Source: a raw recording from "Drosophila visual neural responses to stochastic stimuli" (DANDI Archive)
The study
The authors altered ion channel expression in single cell types of the Drosophila motion-detection circuit and asked how the timing of their signals bears on speed tuning in the direction-selective T4 (light-edge) and T5 (dark-edge) cells.

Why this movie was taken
It is one of many recordings, from flies with manipulated cell types and from controls. By its label (T4T5_GC6f_Slo), this female is a genetic control: a slowpoke potassium channel overexpression transgene with no target cell type. The optic lobe of the living fly was imaged by two-photon microscopy (930 nm); T4 and T5 carry GCaMP6f, brighter when calcium rises. Left: fluorescence, fixed contrast. Right: dF/F against each pixel's 25th percentile in this clip, -45.2% (black) to +439.7% (white), dim pixels damped. The clip covers 0 to 59.69 s of a longer recording; each of 195 frames averages 4 raw frames (about 0.31 s, using 13 Hz; the series header says 3 Hz, taken to be an error), so faster events are blurred. Visual stimuli were used, but their content and times in this clip are not stored. Stripes or uniform flicker are probably stray stimulus light. Frames appear already motion-corrected, which can leave jumps and black margins; one shifted raw frame was moved back. Bleaching is uncorrected. Scale and orientation unknown.

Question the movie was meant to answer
In this control, where and when does T4/T5 calcium fluorescence change, if at all, during a session with visual stimuli?

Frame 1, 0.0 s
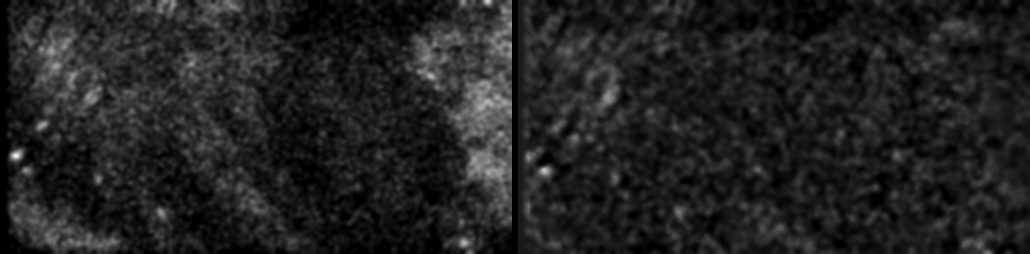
T4 and T5 are the first direction-selective neurons in the fly's motion pathway. From other work, T4 dendrites in medulla layer 10 compare light-edge signals from neighbouring columns, and T5 dendrites in lobula layer 1 do the same for dark edges. Because their inputs differ in timing, motion in one direction sums best, and the axons carry the result to four direction-specific layers of the lobula plate (PMC5582866). Depolarisation opens voltage-gated calcium channels, and GCaMP6f reports the calcium rise. Slowpoke, a calcium-activated potassium channel, would reshape signal timing if overexpressed, but here the transgene has no target cell type, so the circuit should show its unaltered responses.

At the start, T4/T5 calcium is near baseline: dF/F is low and grainy across nearly all the tissue. Baseline GCaMP is strongest in a lobed region at one edge, probably packed with T4/T5 processes or cell bodies, and weaker in a diagonal band, perhaps fibres or neuropil. On the opposite side lies a group of fine oblique neurites, modestly above baseline; a small ring among them is probably a chance arrangement of these processes, not a cell body. The adjoining bright and dark spots nearby could reflect slight tissue displacement rather than calcium. No coordinated response is visible yet.

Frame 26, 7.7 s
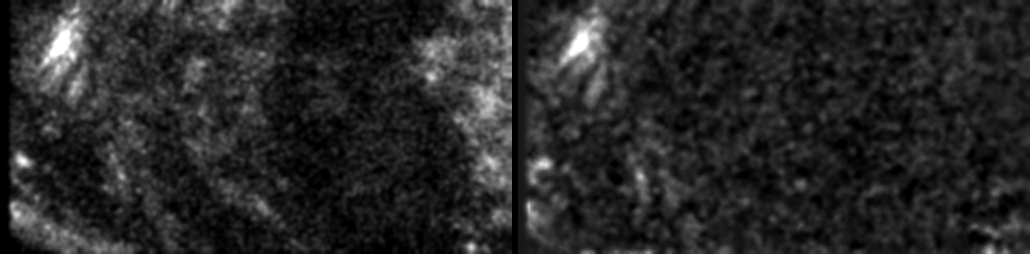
A small group of T4/T5 neurites now carries far more GCaMP6f signal than before, while most of the labelled tissue stays near baseline. The site flares for about a second around 0.9 s, flickers weakly until about 6 s, then lights up at 7.4 s; by 7.7 s it is a strong patch with strands fanning from it, near the top of the dF/F scale. A fainter, longer process between it and the diagonal band begins to rise in the same sample. The lobed region shows no matching rise, so this is not a population-wide response or uniform stray light.

The likely cause is local calcium entry: neighbouring axons or neurites depolarise as a stimulus crosses their receptive fields, and voltage-gated channels open. Two other control flies, recorded separately, also go from quiet to active between 7.4 and 8.0 s, which a shared stimulus schedule would explain and chance movement of this fly would not. Thin fibres nearby still appear and vanish between samples, so tissue movement alters the patch's form, but it probably did not make the response. What was shown is unknown.

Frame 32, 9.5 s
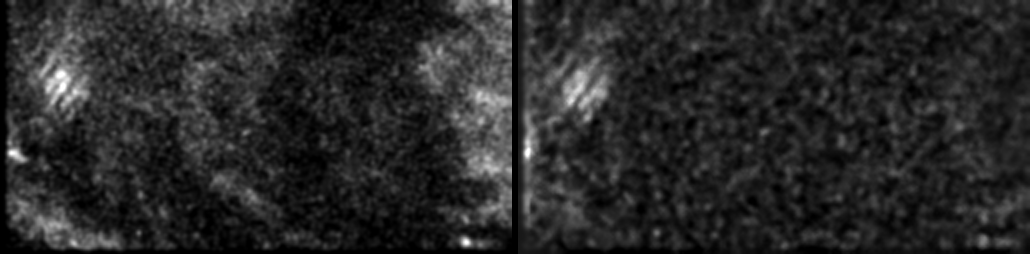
The neurite patch holds its high GCaMP6f signal for about a second and a half, then weakens: it stays strong through 8.9 s and is clearly dimmer, though still well above baseline, by 9.2 to 9.5 s. A long thin process beside it rises with it, peaks near 8.0 s and fades by 9.5 s. The rest of the T4/T5 tissue stays mostly near baseline, apart from a modest rise along the neighbouring field border, so nothing population-wide happens.

The smooth fall suits calcium clearance as the drive ends, and because it is slower than GCaMP6f's own decay, some calcium entry probably continues. Meanwhile the patch changes form, from one thick strand with a fan to several parallel strands, then two, then a looser set slightly farther along. Calcium cannot rearrange neurites this fast, so this is tissue movement. The compact edge spot doubles with a similar offset in some samples, so the parallel strands are probably often one neurite repeated by averaging displaced raw frames. Displacement within the plane does not explain the summed signal over the whole patch, which stays about three times its resting level through the shifts.

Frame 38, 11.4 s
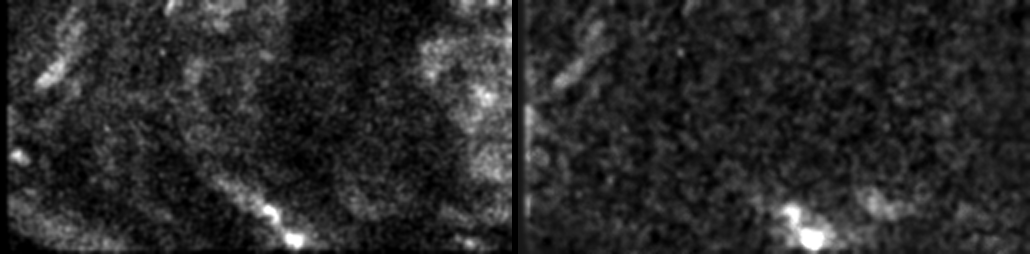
A second small set of T4/T5 processes now carries a strong GCaMP6f signal, this time along the diagonal band, while the first patch fades. A compact bead appears at the band's end within one sample at 11.1 s. By 11.4 s it has stayed in place and been joined by a second bead farther along the band, while a separate, fainter patch has risen nearby. Beads on a strand would suit swellings of one or a few neurites filling with calcium as they depolarise. The move from one site to another is what a stimulus crossing successive receptive fields would produce, since these neurites are arranged retinotopically (PMC5582866).

The background has also been climbing since about 7.4 s, nearly uniformly over bright and dark tissue. It is probably stray light from a brightening stimulus display, so these responses may belong to the light-edge pathway, T4. A similar cluster lights up at 11.1 s in another, steadier control fly. Movement still changes the outline of the first patch and of the lobed region, but a focal shift in this fly would not explain that match. The lobed region shows no strong dF/F rise, so there is still no population-wide response.

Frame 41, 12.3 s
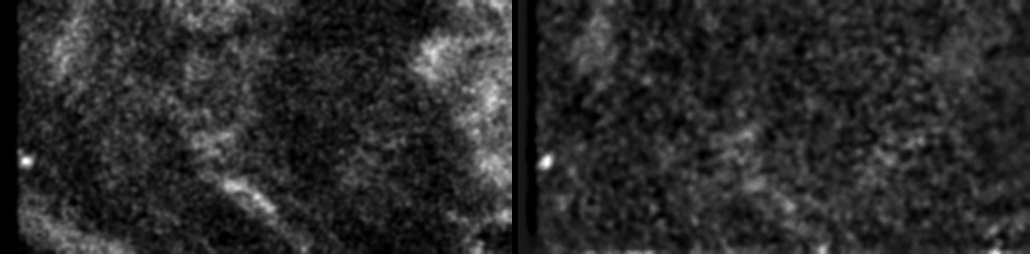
The second set of T4/T5 processes loses most of its GCaMP6f signal in under a second, after the signal has moved along the band. By 11.7 s the bead at the band's end has dimmed sharply, while a broader stretch farther back along the band is at its strongest and the separate patch is slightly stronger. By 12.0 s all have dropped, the stretch to less than half its peak rise, leaving a modest strand still above baseline at 12.3 s.

Neighbouring neurites active in turn, each clearing its calcium as the next fills, would explain this order: bead first, then the stretch behind it. The background glow is levelling off at about the same time, as if the brightening of the display were ending. The corrected image does jump sideways at 12.0 to 12.3 s, so movement blurs the end of the response, but another control fly also falls quiet within the next half second, which favours the end of a shared stimulus.

A compact spot at the opposite edge rises in dF/F by 12.3 s, yet it was already bright at 11.4 s; it has probably just shifted onto normally dimmer pixels. No population-wide response appears.

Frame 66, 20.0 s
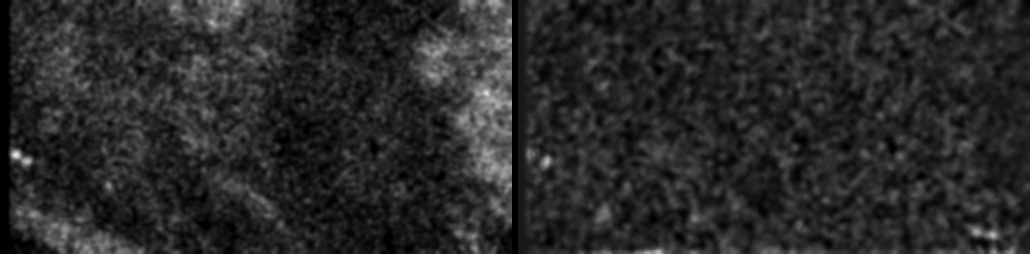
The T4/T5 tissue goes through one modest local episode and then returns to a quiet baseline. The first patch's neurites, on the side away from the lobed region, are faintly raised at 12.3 s and lost by 13.5 s. They return in one sample at 14.5 s as two parallel strands, their sharpest and brightest form, dim, rise again from 15.4 to 16.3 s, and are nearly gone by 17.5 s.

A few neighbouring neurites may have depolarised twice and let calcium in. Movement is a stronger rival here than for the earlier patch and beads: the background glow is steady and high, another control fly is silent throughout this stretch, and this fly's tissue shows some of its largest displacements between 12.6 and 16.3 s. At 16.0 s the diagonal band shows dark lines in dF/F, as displaced tissue would, so the strands may have drifted into focus and out again.

The compact spot at that edge stays bright while its position and its appearance, single or paired, vary, supporting displacement rather than calcium. By 20.0 s the band is dim and only small spots beside the lobed region's edge remain raised. A bright, steady display thus seems to drive these neurons little, as expected of cells tuned to moving edges.

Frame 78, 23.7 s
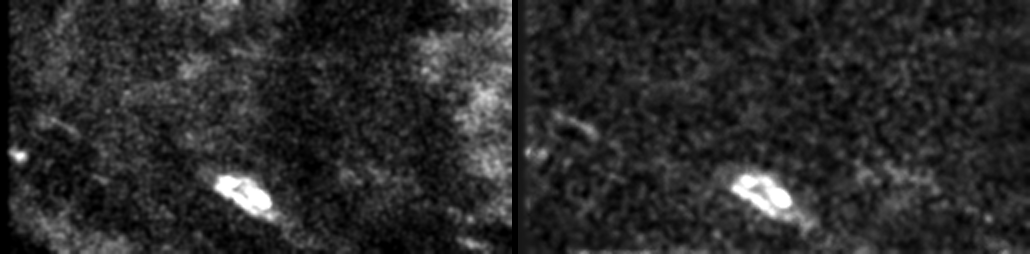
A compact group of T4/T5 processes in the diagonal band now carries the strongest GCaMP6f signal since the first neurite patch, after several seconds of quiet. The rise starts at the band's outer end, faintly at 23.1 to 23.4 s; at 23.4 s a small beaded ring also appears farther back, and by 23.7 s it reaches the top of the scale as thick beads around a darker core, with a fainter tail. This is the stretch that followed the end bead at 11.7 s, so the same neurites, or close neighbours, are recruited again in the same order. The beads are probably swellings filling with calcium through voltage-gated channels.

The background glow has been falling since about 20.5 s, so the display is probably darkening and this may be a dark-edge response of T5. Another control fly lights up a similar cluster at 23.1 to 23.7 s, which supports a shared stimulus. The lobed region and edge spot hold roughly their places, although a thin fibre at the opposite side strengthens at the same time and could reflect movement.

Faint patches also rise between the group and the lobed region, but the region itself stays near baseline, so the change remains local.

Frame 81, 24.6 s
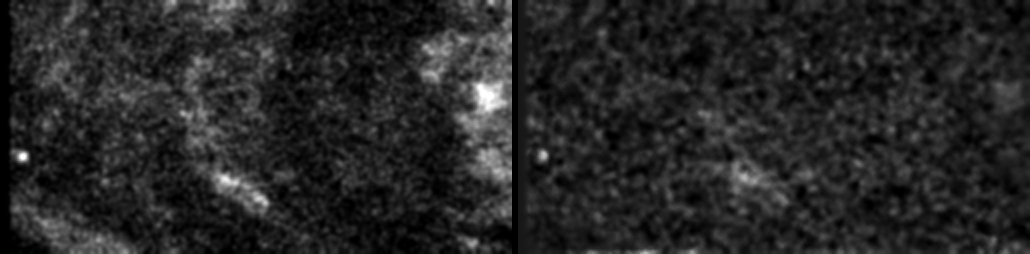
The compact group of T4/T5 processes loses about two-thirds of its extra GCaMP6f signal in half a second. It is still at the top of the dF/F scale at 24.0 s, has shrunk to a slender strand at about half that rise by 24.3 s, and is a weak haze at about one-third by 24.6 s. This steep fall that flattens into a slower tail is what calcium clearance predicts: the calcium channels close, and buffering and extrusion remove the calcium. A modest fluorescent strand persists at the same site.

Movement still shapes details: the beads and dark core merge into a lumpy mass before the strand emerges, and the thin fibre at the opposite side vanishes by 24.0 s. It need not explain the loss.

The faint patches toward the lobed region also fade by 24.3 s. One lobe there brightens by nearly half at 24.6 s while its neighbours do not. That looks small on this dF/F scale because the lobe is already bright; it could be local calcium or tissue entering focus, and one sample cannot decide. No population-wide response appears.

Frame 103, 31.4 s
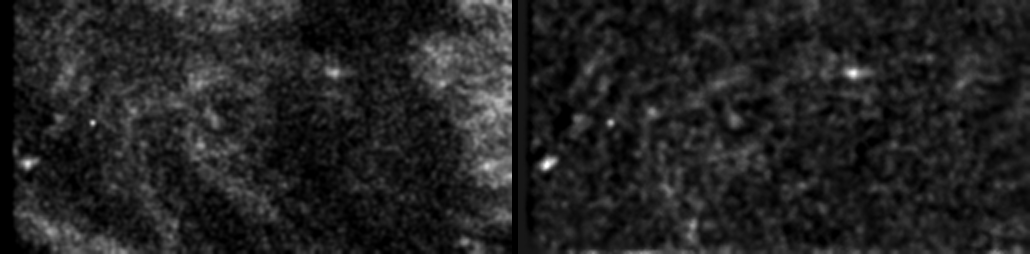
T4/T5 activity continues at a modest level after the last large episode, and it moves from the diagonal band toward the dark gap. Another cluster of processes, at the far end of the band from the strand left by that episode, climbs from 24.9 s and peaks at 25.8 s, with a compact spot at the gap's margin raised in the same samples. The cluster decays slowly and is not at rest until about 29.5 s. By 28.3 s a patch within the dark gap has brightened and stays raised for about a second and a half. Neurites recruited in turn, each followed by clearance, fit this progression.

The background glow falls through 26.5 s and then stays low, so the sequence begins as the display probably darkens and outlasts that change. The leftover strand dims gradually rather than vanishing, as residual calcium would. The bright lobe also returns to its usual level over nearly two seconds while its neighbours stay flat, which makes a local calcium rise plausible there too.

The gap patch weakens to a low level near 30.5 s, then a compact spot flares within it at 31.4 s. The edge spot jumps in the same sample, so movement may sharpen it, but the site was already active. No population-wide response is seen.

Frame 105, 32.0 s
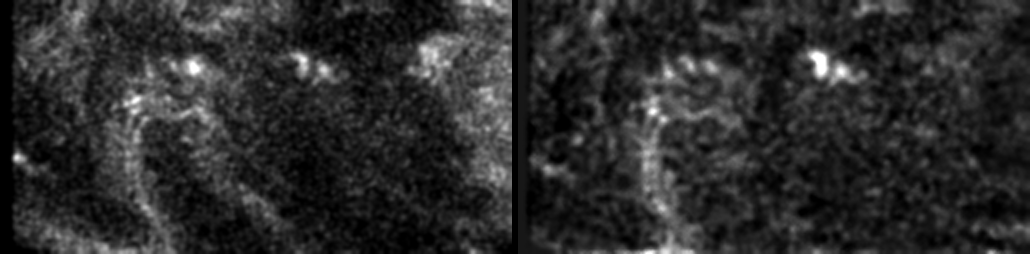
A long bundle of T4/T5 processes now carries raised GCaMP6f signal along much of its length, the most extensive change so far. The bundle follows a path already faintly fluorescent at 31.4 s, and it was weakly raised with the first patch near 8.0 s. At 31.7 s it brightens within one sample, with an intense bead at its bend, and by 32.0 s it resolves into parallel strands, a thin side process and a row of beads beyond the bend. Calcium entering several neighbouring axons would light such a branching path.

The background glow starts to climb again in the same samples, about 24 s after its first rise, so the display is probably brightening once more. Another, steadier control fly shows a bent process and a gap patch of very similar form lighting up at 31.4 s. These matches make a stimulus-driven response much more likely than focal drift. Movement still contributes to form: the strands sharpen and the edge spot shifts, and the parallel strands may be separate axons or one process repeated by averaging.

The spot in the gap spreads, then becomes two thick beads near the top of the scale. The lobed region stays near baseline in dF/F, so the change is not population-wide.

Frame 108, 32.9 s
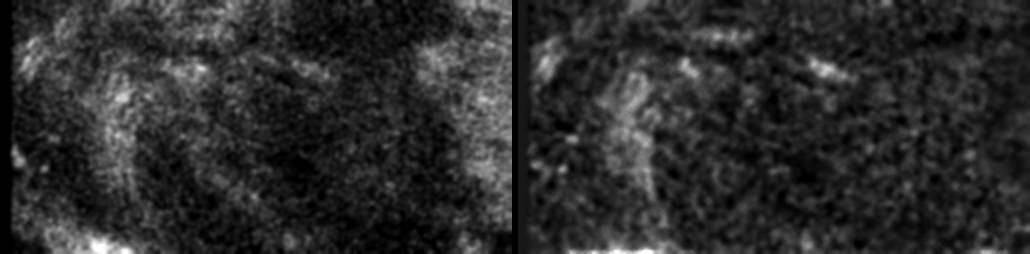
The long bundle of T4/T5 processes is still active: its summed GCaMP6f signal peaks at 32.3 s and is only slightly lower at 32.9 s. Its shaft is sharp and strong at 32.3 s, then spreads into a fan by 32.6 s and a broad haze by 32.9 s, so the weaker look is mainly blur from moving tissue, not calcium clearance. The axons probably remain depolarised. The thin side process is lost by 32.3 s, and a bead near the bend is brightest at 32.6 s.

The response is also recruiting more tissue. Parallel fibres at the far edge, where the first neurite patch lay, brighten by 32.6 s, as do processes along the nearby field border. Both sites also rose with the bundle near 8 s, so they are probably driven again rather than merely drifting into view. The background glow is still climbing, which fits a stimulus still in progress.

The gap spot falls from its 32.0 s peak but stays raised, and the row of beads beyond the bend fades by 32.9 s, so neurites do not all follow one time course. The lobed region remains near baseline in dF/F, so no population-wide response appears.

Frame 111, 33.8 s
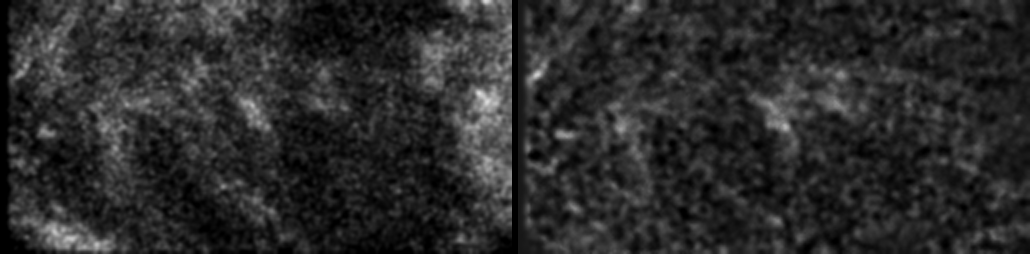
The long bundle of T4/T5 processes now begins to lose its GCaMP6f signal. At 33.2 s its haze becomes a sharp, forked strand with about the same summed signal as before; by 33.5 s it has broken into fragments beside a thin line, and by 33.8 s it is a faint trace carrying less than half that signal. The sharpening is movement, since the far-edge fibres sharpen in the same sample. The fall across the whole bundle is steadier and suits calcium clearance as these axons' drive ends.

The activity is passing to other neurites. The gap spot weakens, then spreads into a diffuse patch by 33.8 s, while a neighbouring group of processes between it and the bundle becomes moderately raised with a short tail. With the background glow still climbing, new local calcium entry as a stimulus reaches the next receptive fields is likely, although one sample cannot exclude neurites entering focus. The border tissue dips at 33.2 s and recovers, so it has not yet returned to rest. The lobed region remains near baseline, so no population-wide response appears.

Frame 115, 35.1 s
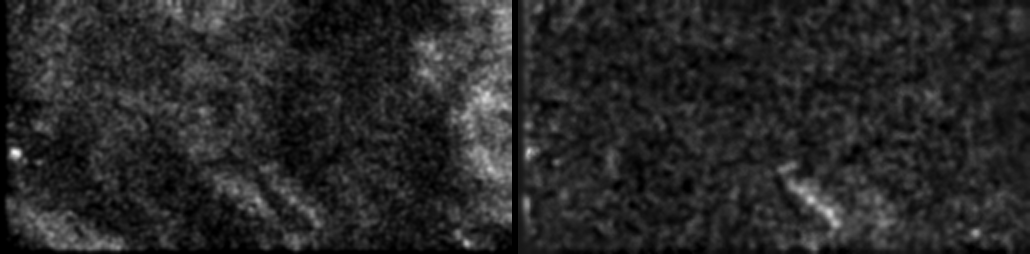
The T4/T5 processes between the gap spot and the long bundle carry a brief, strong GCaMP6f signal, which then travels along neighbouring neurites toward the field border. The group that was moderately raised at 33.8 s nears the top of the dF/F scale at 34.2 s. By 34.5 s it is a haze with an intense bead at its end, by 34.8 s the signal lies along a diagonal strand beyond that bead, and by 35.1 s its brightest part is farther along the strand. Four successive steps in one direction are best explained by adjacent neurites depolarising in turn as a stimulus crosses neighbouring receptive fields. The climb in background glow is levelling off over the same second.

Movement accounts for some detail: at 34.2 s the gap processes and a slender strand of the bundle sharpen together, and the edge spot reappears and shifts.

At 35.1 s the active strand is thin and beaded, beside a parallel strand with little dF/F. This is probably an active neurite next to a resting one, although displacement onto normally dim tissue could add to the contrast. The lobed region remains near baseline, so the change is still local.

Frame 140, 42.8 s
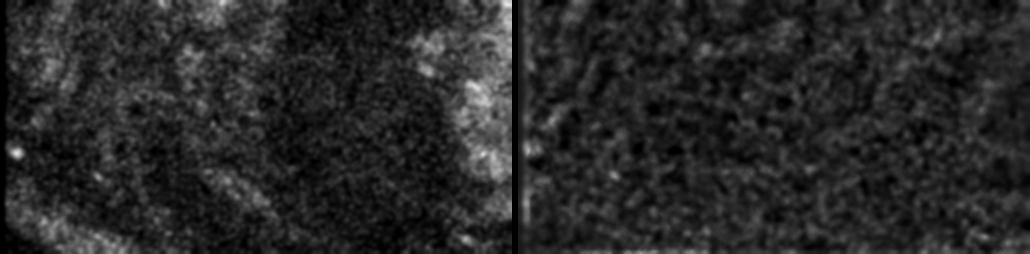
The travelling T4/T5 signal reaches the end of the diagonal band and then dies away. At 35.4 s the beaded strand is dim and an intense bead lights up at the field border, at the site where a bead opened the second episode at 11.1 s; it is weaker at 35.7 s and gone by 36.0 s. Here the bead comes last, after the strand, the reverse of the earlier order, as would happen if the stimulus crossed these receptive fields the other way. Calcium is then cleared, and no strong episode appears over the next six seconds.

The parallel strand remains visible through 42.8 s with little dF/F, so it is probably resting indicator in a labelled neurite. The background glow stays high and steady, so a bright display without change drives these processes little, as during the earlier plateau.

Tissue movement continues and is at times large: the edge spot shifts, and at 42.8 s the lobed region looks crisper and faint curved lines appear near the opposite edge. It produces no large dF/F rise, which argues that movement alone did not create the strong episodes. Steady activity could still be hidden in the baseline.

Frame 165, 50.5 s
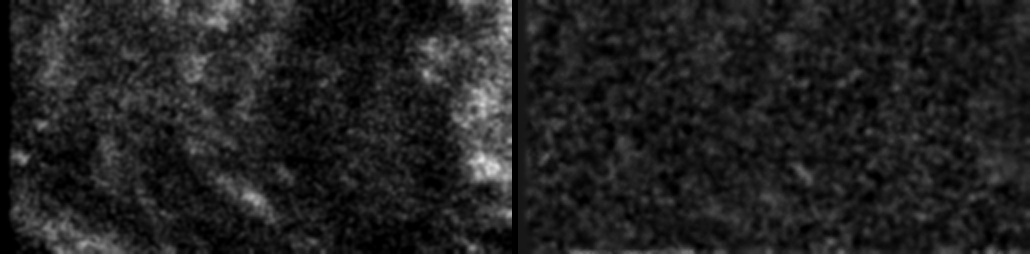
T4/T5 processes respond again from 45.5 s, after nine quiet seconds. A diffuse group between the band and the dark gap, with a cluster higher up, rises at 45.8 to 46.2 s. A compact process at the gap's margin then flares from 46.5 s and reaches the top of the dF/F scale at 46.8 s, with a short taper like a neurite swelling joined to a thinner process. It is lost in a blurred sample at 47.4 s, returns strongly at 47.7 s and fluctuates, still well raised at 49.5 s, until only a sliver remains at 50.5 s. Weak patches in the first group return between 48.3 and 49.5 s.

The spot keeps nearly the same place for three seconds, and the tail far outlasts a single GCaMP6f response, so calcium entry probably continued or repeated. The background glow falls from about 44.5 to 49 s, so the display is probably darkening and these may be dark-edge responses of T5. Another control fly is also active from about 46 to 49 s.

One lobe of the lobed region brightens gradually from about 48 s, by roughly a quarter at 50 s, while its neighbours do not. This may be local calcium or slow focal drift. There is no population-wide response.

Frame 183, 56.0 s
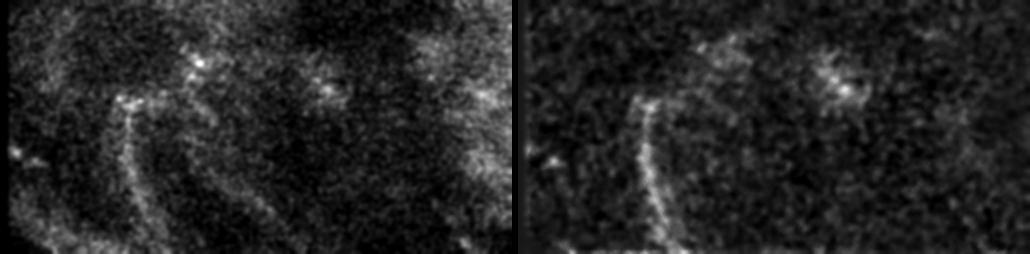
A long, bent T4/T5 process and two smaller sites now carry raised GCaMP6f signal together, ending several quiet seconds. A small arc in the dark gap is faintly raised at 53.2 s and nearly lost at 54.2 s. By 55.1 s a patch in the gap and a bead at the upper end of the diagonal band have brightened, and both persist at 56.0 s. The long process is weakly raised at 55.7 s and, by 56.0 s, along its length, with a short branch at its bend.

The gap patch again precedes the bent process, much as at 31.4 to 31.7 s and 24 s later, and the background glow again starts to climb from its low level as they respond. These are probably the same neurites, driven again by a repeated brightening of the display. Another control fly lights up its similar bent process and gap patch by 55.7 to 56.0 s, and two flies would not return to one focal plane on the same schedule. Movement still contributes to form: by 56.0 s the resting strand is longer and fainter, the lobed region more diffuse, and the edge spot shifted. The lobed region shows no strong rise, so the change is not population-wide.

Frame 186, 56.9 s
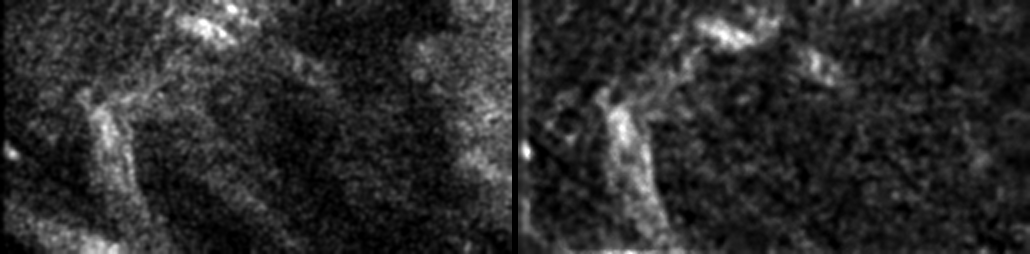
The long bent T4/T5 process stays active-looking for the whole second, and a second group of processes joins it, making this one of the most sustained episodes so far. The process carries raised GCaMP6f signal in every sample and grows stronger and broader, until at 56.9 s it appears as two strands meeting at the bend. The gap patch peaks earlier, at 56.3 s, and then weakens, while the processes at the upper end of the diagonal band go from a faint fork to an intense bead at 56.6 s and a thick patch at 56.9 s. A faint path now links them to the bend, so they may belong to one bundle whose neurites depolarise at slightly different times.

Persistence through changing displacement favours some real calcium entry. Still, curved fibres appear for one sample at 56.3 s, and the process has shifted by 56.9 s, so the doubling could be averaging of displaced frames. The resting strand and lobed neuropil stay near baseline, so the response remains local.

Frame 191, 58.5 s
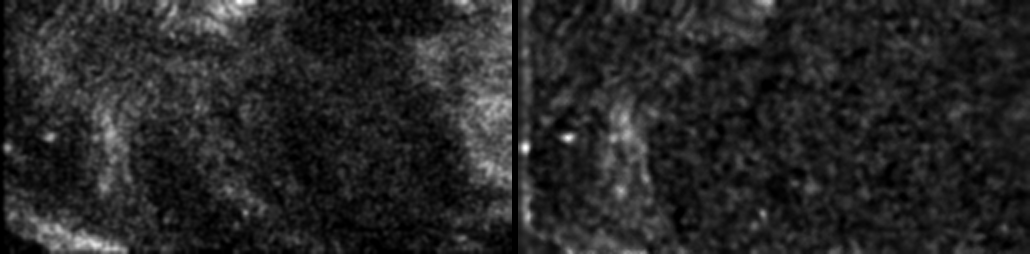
The long bundle of T4/T5 processes is now returning toward rest, but its parts do so at different times. The gap patch shrinks through 57.5 s and is almost lost by 57.8 s, as is the path linking the bend to the upper processes. The bent process keeps a strong GCaMP6f signal through 57.5 s, then declines to about half its peak rise by 58.5 s. The upper group instead peaks last, at 57.8 s, as several bright strands, and has dropped to about a third of that two samples later. Processes along the nearby field border stay raised through 58.5 s, as they did after 32.6 s. Neurites that depolarised at slightly different times, then cleared their calcium, would give this order.

Movement shapes the detail. The bent process blurs at 57.8 s and partly resolves into strands again at 58.2 s, the edge spot jumps, and the upper group shifts toward the field border, so part of its loss may be tissue leaving view. Another control fly's upper group also peaks after its gap patch, which favours a real sequence. The lobed region stays near baseline in dF/F, so the episode remained local.

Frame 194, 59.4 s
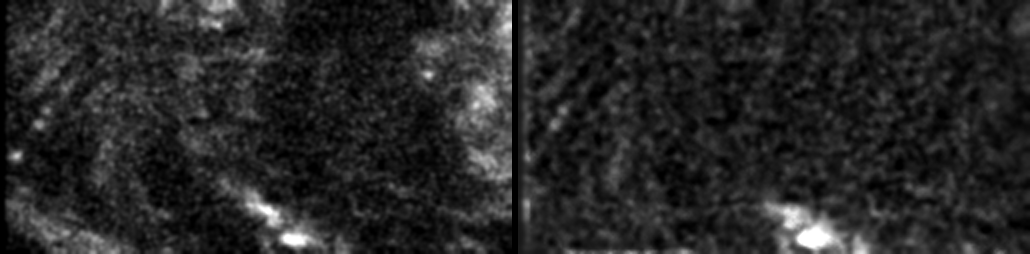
As the long bent T4/T5 process returns to rest, a separate set of neurites switches to a strong GCaMP6f signal. The bent process sharpens to a slender strand at 58.8 s, is close to baseline by 59.1 s and leaves only a trace, consistent with calcium clearance plus focal drift.

At 59.1 s an intense bead appears at the field border, in line with the diagonal strand, which is visible but has little dF/F. By 59.4 s the bead has grown, and the nearest part of that strand has brightened to near the top of the scale. The bead holds its place, the strand was already in view, and the same site lit up at 11.1 and 35.4 s, about 24 s apart. The background glow is climbing again, so calcium entry driven by a brightening display is well supported. Voltage spreads along neurites in milliseconds, so the delay from bead to strand more likely reflects neurites recruited at different times than slow conduction.

Movement persists: the edge spot shifts and fine fibres sharpen with little dF/F. The lobed region stays near baseline, so the response remains local, and its decay is not yet seen.

